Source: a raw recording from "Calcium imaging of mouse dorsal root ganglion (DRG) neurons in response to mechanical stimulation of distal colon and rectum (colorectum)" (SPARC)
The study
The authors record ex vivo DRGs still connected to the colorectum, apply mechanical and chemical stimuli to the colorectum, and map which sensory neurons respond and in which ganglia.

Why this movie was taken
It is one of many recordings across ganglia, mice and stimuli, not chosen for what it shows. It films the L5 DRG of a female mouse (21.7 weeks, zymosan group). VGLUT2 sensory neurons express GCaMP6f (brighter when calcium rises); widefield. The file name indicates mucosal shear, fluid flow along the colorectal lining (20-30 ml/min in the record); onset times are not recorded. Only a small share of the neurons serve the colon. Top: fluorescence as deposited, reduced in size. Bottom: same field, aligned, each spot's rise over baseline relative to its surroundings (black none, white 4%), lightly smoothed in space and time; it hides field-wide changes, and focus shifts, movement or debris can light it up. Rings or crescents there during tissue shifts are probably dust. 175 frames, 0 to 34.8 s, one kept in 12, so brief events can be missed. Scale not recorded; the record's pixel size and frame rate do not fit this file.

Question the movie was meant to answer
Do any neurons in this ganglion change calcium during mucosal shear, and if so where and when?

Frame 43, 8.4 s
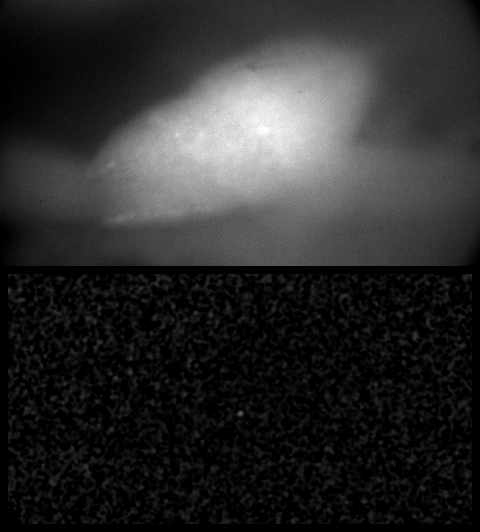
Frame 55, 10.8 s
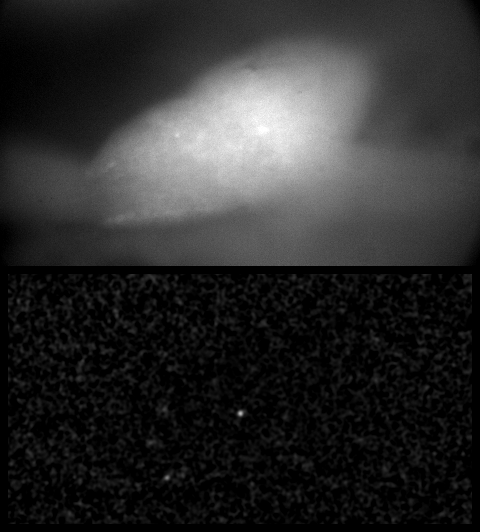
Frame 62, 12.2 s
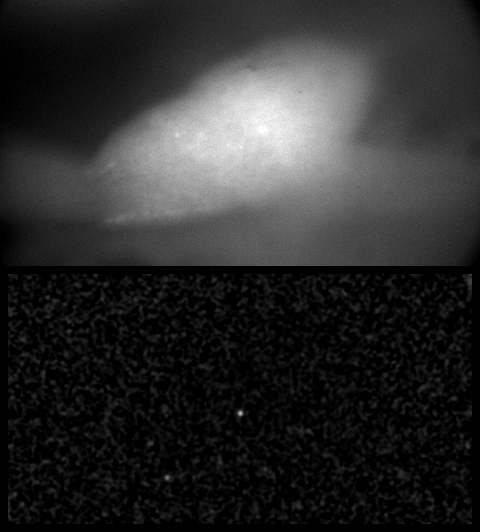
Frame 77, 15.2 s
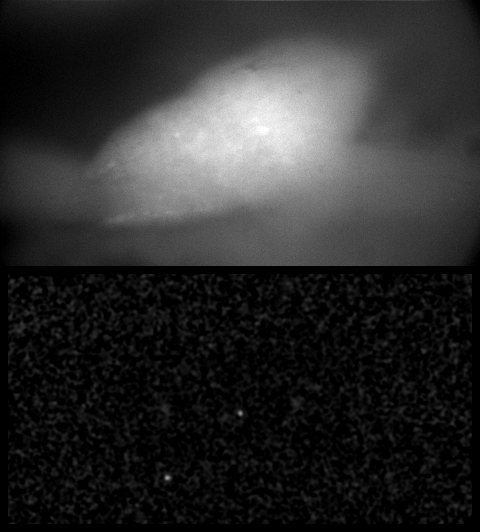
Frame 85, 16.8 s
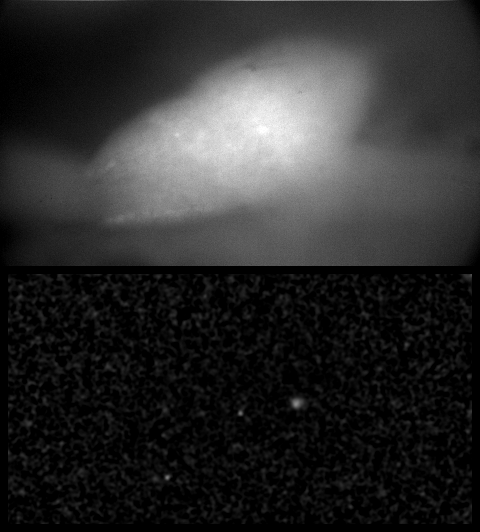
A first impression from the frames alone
Two L5 neurons hold raised calcium through the probable flow period and recover when it ends. Seen: the central spot is at the limit of detection at 8.0 s, clear at 8.4 s and near 5% by 9.4 s. The marginal spot starts near 9.2 s and peaks near 14 s. Both persist with fluctuations to 27.2 s, when the whole ganglion springs back, and both are at baseline by about 28.6 s. Established: DRG GCaMP6f transients usually clear in 1 to 2 s, so signals lasting about 18 to 20 s need repeated spikes or continued calcium entry. Inference: these are slowly adapting shear-driven afferents. That would be unusual in L5, where an earlier study of this preparation found the few colorectal afferents responding only to strong distension (PMC6513768). Recruitment by zymosan is a guess. Neither place lit up in a distension run with the same layer label despite larger tissue movement.

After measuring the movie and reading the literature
Two L5 sensory neurons stay active during probable flow
In one mouse ganglion that rarely serves the colon, two nerve cells lit up three to four seconds after fluid flow probably began, stayed raised for about 19 seconds, and faded as it probably stopped, while showing nothing during colon stretching; this was seen once, and flow times were not recorded.

Two small cells in one L5 ganglion show long calcium signals, each seen once. The central one rises at 8.2 s and the marginal one at 9.6 s; both peak just above 4% over their surroundings, sink to about 60-65% of their early level, and fall to half of the late level at 27.8 and 28.2 s. They fluctuate: neither stays above half maximum for more than 9.0 or 11.2 s without a break. They are the two strongest sustained rises in the ganglion. The tissue moves at about 5.2 s and returns at 27.2 s, but the cells ignore the first movement for 3-4 s, and the shift could explain at most 0.32%. The signals are in the unprocessed images, so neither alignment nor display made them. Keeping one frame in twelve hides single spikes.

Is it the flow? Valve times, a sham trial and a repeat in this focal plane are missing. The other shear run moves on the same schedule, while both distension runs show several separate steps, so I infer flow from about 5 to 27 s. The two cells answer 0 of 8 distension steps; in the same-plane run the same test finds other cells easily. Against this, the second shear run, focused elsewhere, shows nothing at the central cell and only a hint at the marginal one. Two of three weaker sites that rise in the main movie do recur there and not in distension, though their fall at the end is not clear.

Chance timing is the main alternative. One broad cell flashes at unrelated times in three runs, and the L6 shear movie is full of scattered activity. Unbroken signals this long are rare there, 1 of 43. I put chance at about 20%.

'Slowly adapting shear-driven afferents' goes beyond what was seen. The delay also suits warmth or chemistry of the buffer, release of mediators by the lining, or muscle contraction. Distension steps were only 4-5 s long. Colon origin and zymosan's role are untested.

In print, neurons that answer shear but not distension are a defined class here, usually firing below 2 Hz, and GCaMP6f signals sum above 0.5 Hz. A review describes brief bursts to stroking, a shorter stimulus. The nearest paper found seven L5 afferents of 791, all high-threshold muscular. What is left as new is two candidate cells of a known class in an unusual ganglion. Logged valves, repeats in this plane, temperature control and retrograde labelling would settle it.

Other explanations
1. Movement, focus or dust. Against: the cells stay flat for 3-4 s after the shift, predicted movement error is at most 0.32%, and place and width are stable. Probability 0.02.

2. Ongoing activity that happened to match. For: one broad cell here flashes at 17.0, 10.0 and 18.2 s in 3 runs, including one distension run; the L6 shear movie has 43 active spots with scattered timing, 8 of 43 with a longest run ending within 1 s of 8 s or 30 s. Against: only 1 of 43 L6 spots stays above half maximum for 10 s or more (median 3.6 s), against 9.0 and 11.2 s for these two cells; the two cells end 0.4 s apart. Probability 0.2.

3. Evoked by flow but through buffer temperature or chemistry, mediator release from the lining, or muscle contraction. For: 3-4 s delay. No buffer temperature was found in the passages read. Not excluded; about 0.4 if evoked.

4. Non-colonic neurons pulled by the displaced preparation. Against: larger shifts in the distension runs leave both cells silent. Those steps last only about 4-5 s, so a response needing a longer hold is not excluded. Probability 0.08.

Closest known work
PMC6513768, opened in part, the nearest: same preparation, indicator and stimulus; 'typical' shear response in Fig. 3C (not viewable). Differs: 7 of 791 afferents in L5, all seven high-threshold muscular, none mucosal; no shear response duration found in the passages read. Left as new: 2 distension-silent L5 cells with long signals in a probable shear period, in one zymosan mouse.

PMC7991386, opened in part: same classes; shear-evoked spikes usually below 2 Hz; L5 pooled with L6 and S1 by class.

PMC6288476, opened in part, review: mucosal afferents are silent at rest and give a brief burst to stroking. Flow is a longer stimulus, so this does not contradict. Zymosan lowers the share of silent afferents, with a rise in the high-threshold serosal class.

PMC11263295, opened in part: few distal-colon neurons traced to L5, most to L6.

PMC10501318, opened in part: colon brush and balloon with GCaMP6f, sacral ganglia; not L5, not flow.

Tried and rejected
- Could processing have made it? The signal is in the unprocessed top panel, so the panel's baseline and smoothing did not create it. The deposited movie was reduced in size and 1 in 12 frames kept (5 per second): this cannot create a 19 s rise, but it hides single spikes, so repeated firing and continuous calcium entry cannot be told apart. Smoothing blurs onset and offset slightly.
- My earlier wording that many L6 cells are active for 5-15 s counted total time above half; unbroken runs have median 3.6 s, maximum 11.2 s.
- Offset of the weaker sites is poor evidence: main movie z 1.8, 3.2 and 3.7; other shear run z 0.1-2.7.
- Chance rate of the map: windows above z 3.5 are 1.7% and 0.3% in shear runs, 0.17% and 0.07% in distension; a brief distension response at (137,159) also passes the sustained test at z 5.3.
- Shared pulsation of the two cells: residual correlation 0.19; not claimed.
- Large spot (95,379) in the other shear run stays up after the shift back; at the ganglion edge, not counted.
- S1 saline movie: movement fringes; not used.
- Searches on sustained flow responses and zymosan gave nothing closer.

